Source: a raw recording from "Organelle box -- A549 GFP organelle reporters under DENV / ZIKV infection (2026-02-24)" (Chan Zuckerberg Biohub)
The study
Live A549 human lung adenocarcinoma cells, each well carrying one GFP-tagged organelle marker, were imaged in 3D every 6 hours on a spinning-disk confocal, either uninfected (two replicate wells) or infected with Dengue or Zika virus. The collection allows organelles to be compared across these conditions.

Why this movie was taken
It is one of 17 uninfected control fields with this marker (wells A2 and B2), to set beside 9 Dengue and 9 Zika fields; it was not chosen for what it shows. Left panel: GFP-tagged TOMM70, marking the mitochondrial outer membrane, as a maximum projection that may not span the cells' whole depth. Right panel: label-free phase of the same field, one plane. Both are grey; 0.352 µm per pixel. There are only 4 frames, at 0, 6, 12 and 18 h after the first, so cells can move, divide or detach unseen between them. Fluorescence is shown with gamma 0.7 and fixed contrast, and the brightest parts can saturate. Bleaching, drift and focus are uncorrected. Nuclear and membrane predictions are not shown. Fields of one well may overlap.

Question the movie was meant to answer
Without virus, what do the cells and their TOMM70-labelled mitochondria look like over 18 h, and does anything change?

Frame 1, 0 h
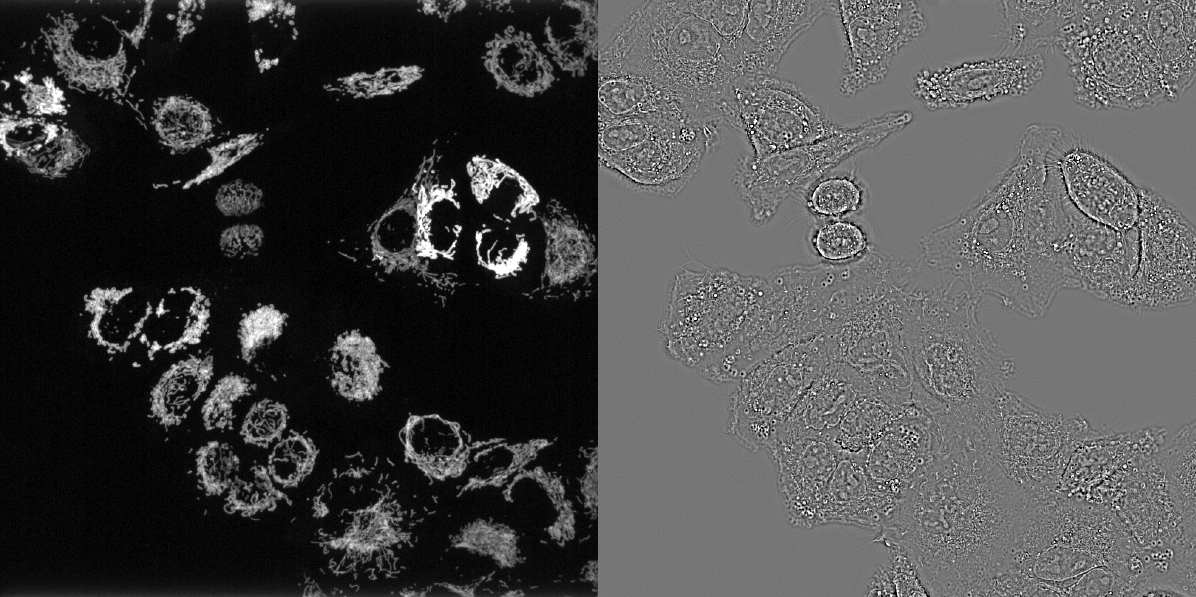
See notes

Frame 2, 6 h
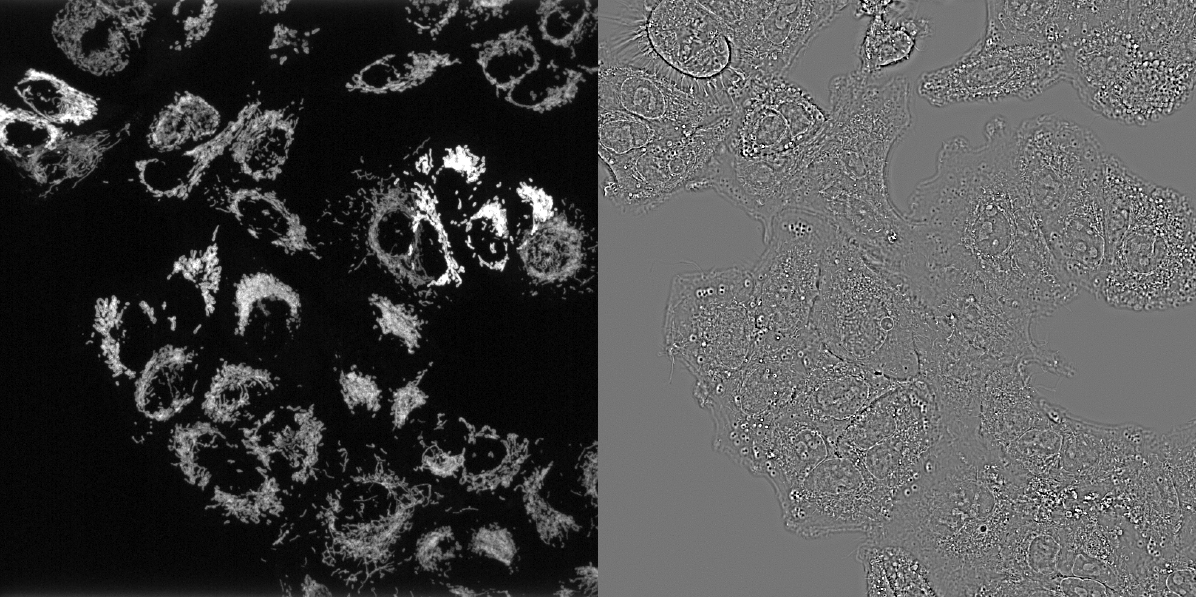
The cells keep cycling and spreading, and the likely daughters of the earlier division have probably returned to interphase. Their rounded forms are gone, and two flat cells near that spot now carry mitochondria around clear nuclear areas, with short tubules reaching outward. This fits the predicted re-adhesion and network rebuilding, although six unseen hours leave their identity inferred. Their stronger TOMM70 signal need not mean new mitochondria, since a rounded cell may extend beyond the projected depth.

Another cell, at the edge of the upper-left island, has probably entered mitosis: it has rounded up within a sharp phase outline and left radiating retraction fibres, while its mitochondria occupy much of the cell body.

Flattened cells now bridge the upper and central islands, probably through migration and lamellipodial spreading as well as division. In the brightest cluster, mitochondria have regrouped into perinuclear clumps with scattered short pieces; transport or fission could explain this, so fragmentation here occurs without virus.

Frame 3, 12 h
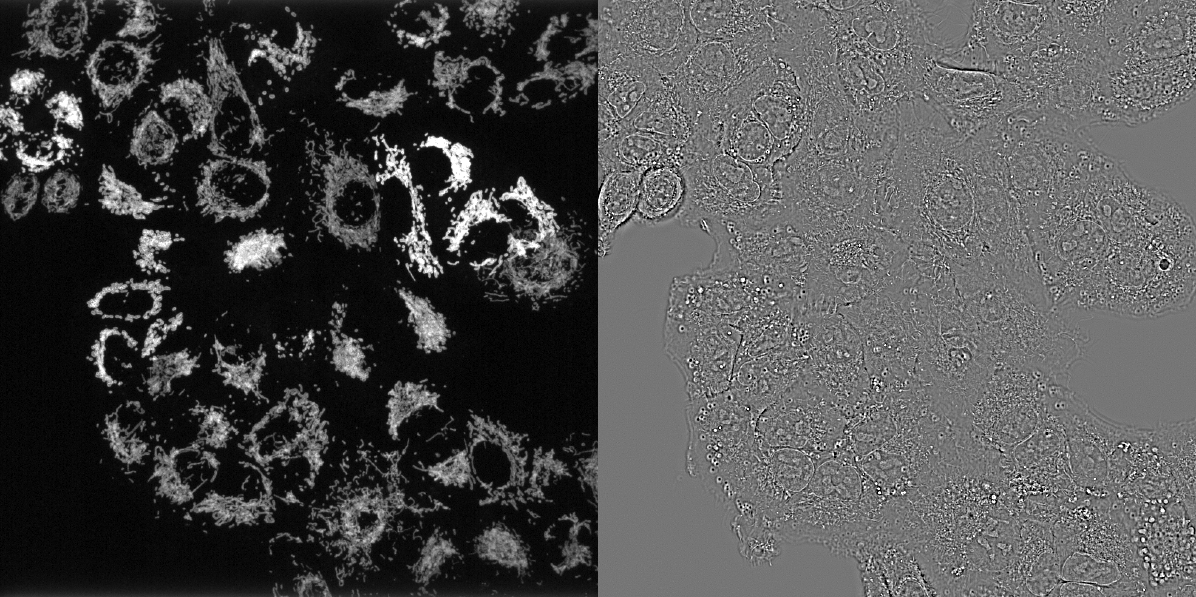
The uninfected cells keep dividing and are closing the sheet. The 6 h mitotic cell has lost its rounded outline, and two flat cells with mitochondria ringing their nuclei now lie near its position, probably its daughters. Below them, a new pair of small, rounded, abutting cells has appeared at the island's edge. Their similarly dim TOMM70 signal makes the dim, thread-rich cell seen there at 6 h the likeliest mother, dividing between frames.

Flat cytoplasm now covers much of the bare gap between the upper and central islands, probably through spreading and migration as well as added cells. The raised cell near the top has flattened too, leaving coarse clumps and isolated round mitochondria.

Mitochondrial form still varies by cell: thin tubules persist in one spread cell, while neighbours hold short, thick pieces or, in one case, a dense mass where a perinuclear crescent probably lay. This looks like local remodelling, not a population-wide shift toward fission; the brightest cells still suggest thickening partly through saturation.

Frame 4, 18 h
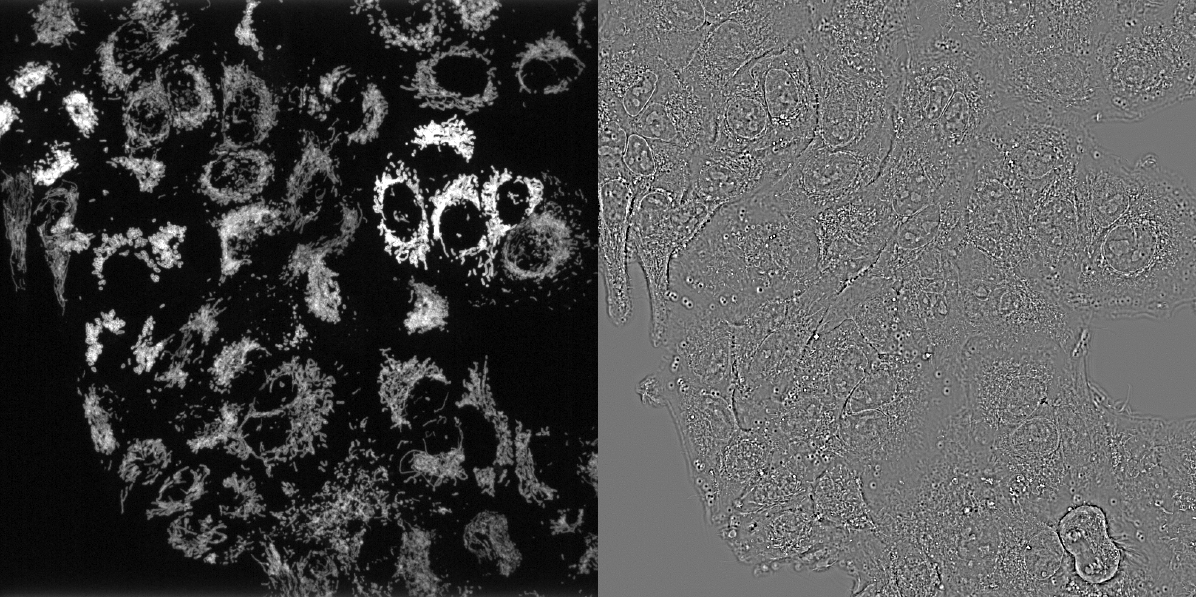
The sheet is still cycling, and the predicted recovery after division appears again. The rounded pair from 12 h has gone; beside its site, two spindle-shaped cells with similarly dim TOMM70 signal, probably the daughters, reach onto bare substrate. Their mitochondria form long threads parallel to the cell axis, as expected if polarised microtubules and transport stretch the network as cells elongate. At the lower right, another cell is finishing division: phase shows a rounded, raised body pinched at its waist, consistent with an actomyosin ring closing, with retraction fibres still attached. Its mitochondria are packed into both lobes.

Compaction looks reversible. The dense mass at 12 h is now probably the angular crescent around a nucleus, and the brightest cells have opened into perinuclear rings. A neighbour on the left keeps coarse, rounded mitochondria, whose cause is unclear.

Over 18 h, uninfected cells divide, spread and remodel individually, without an evident field-wide shift toward fragmentation. Any viral effect must exceed this variation.

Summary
Uninfected A549 cells divided, spread and repeatedly rearranged their mitochondria while remaining a largely adherent, increasingly continuous sheet. At 0 h, islands were separated by bare substrate, a rounded pair was probably finishing division, and a raised, strongly labelled cell had probably entered mitosis. By 6 h the pair had given way to flat cells, the brightest cluster had gone from three cells to four, and another cell had rounded up with retraction fibres. By 12 h that cell too was probably replaced by flat daughters, and a new rounded pair sat at the left island's edge. By 18 h two spindle-shaped cells beside that site carried long, axially aligned mitochondria, while a lower-right cell was beginning to pinch in two. Spreading, migration and division together probably filled the central gap; bare areas persisted at the margins.

TOMM70-labelled mitochondria formed rings, crescents, dense masses and peripheral threads. Microtubule transport, fission and fusion can produce such rearrangements, but six-hour intervals hide the steps. Lineages and apparent reversal of compaction are therefore inferred.

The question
Partly answered. All four frames show predominantly flat, attached cells with TOMM70-labelled mitochondria usually gathered around nuclei, but varying widely in brightness and form. Cell cover rises throughout, about 67, 76, 84 and 89% of the field; two other control fields, one from each control well, also end at 90% or more. Rounded or pinching cells in every frame support ongoing division, although no division was followed from start to finish. The labelled area grows about 1.5-fold while its typical brightness holds, so there is no sign of marker loss. Individual networks change without an evident field-wide shift toward fragmentation, but that is a visual judgement: network length was not reliably measured. Saturation and projection limit morphology, and TOMM70 does not report respiration. One Dengue and one Zika field also filled in, so gap closure alone does not separate the conditions; comparison needs cell-level measurements across the fields.

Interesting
First, some left-side cells have thick, coarse mitochondria from 0 h that look rounder by 18 h, and coarse or isolated round ones recur near the top from 0 h. They could reflect stress, swelling or high tagged-TOMM70 expression. I am confident of the shapes, not the cause. Membrane-potential dyes, unlabelled or low-expressing cells and a reduced-light control could separate these.

Second, the brightest cells at the right remain neighbours throughout and increase from three to four after one of them rounds up. At least two of the four are therefore probably sisters sharing high marker expression. Whether all are one clone is uncertain, since limited migration would also keep them together; frequent imaging or lineage barcoding, with expression measured before and after division, would test it.

Third, the probable mitotic cells at 0, 6 and 18 h all seem to retain thread-like mitochondria, whereas a review describes them as fully fragmented through anaphase, elongating again around cytokinesis (PMC8595210). Mitotic fission may be incomplete here. Confidence is low because packed fragments can resemble threads in projection. Minute-scale 3D imaging, photoactivation and DRP1 perturbation could distinguish these possibilities.

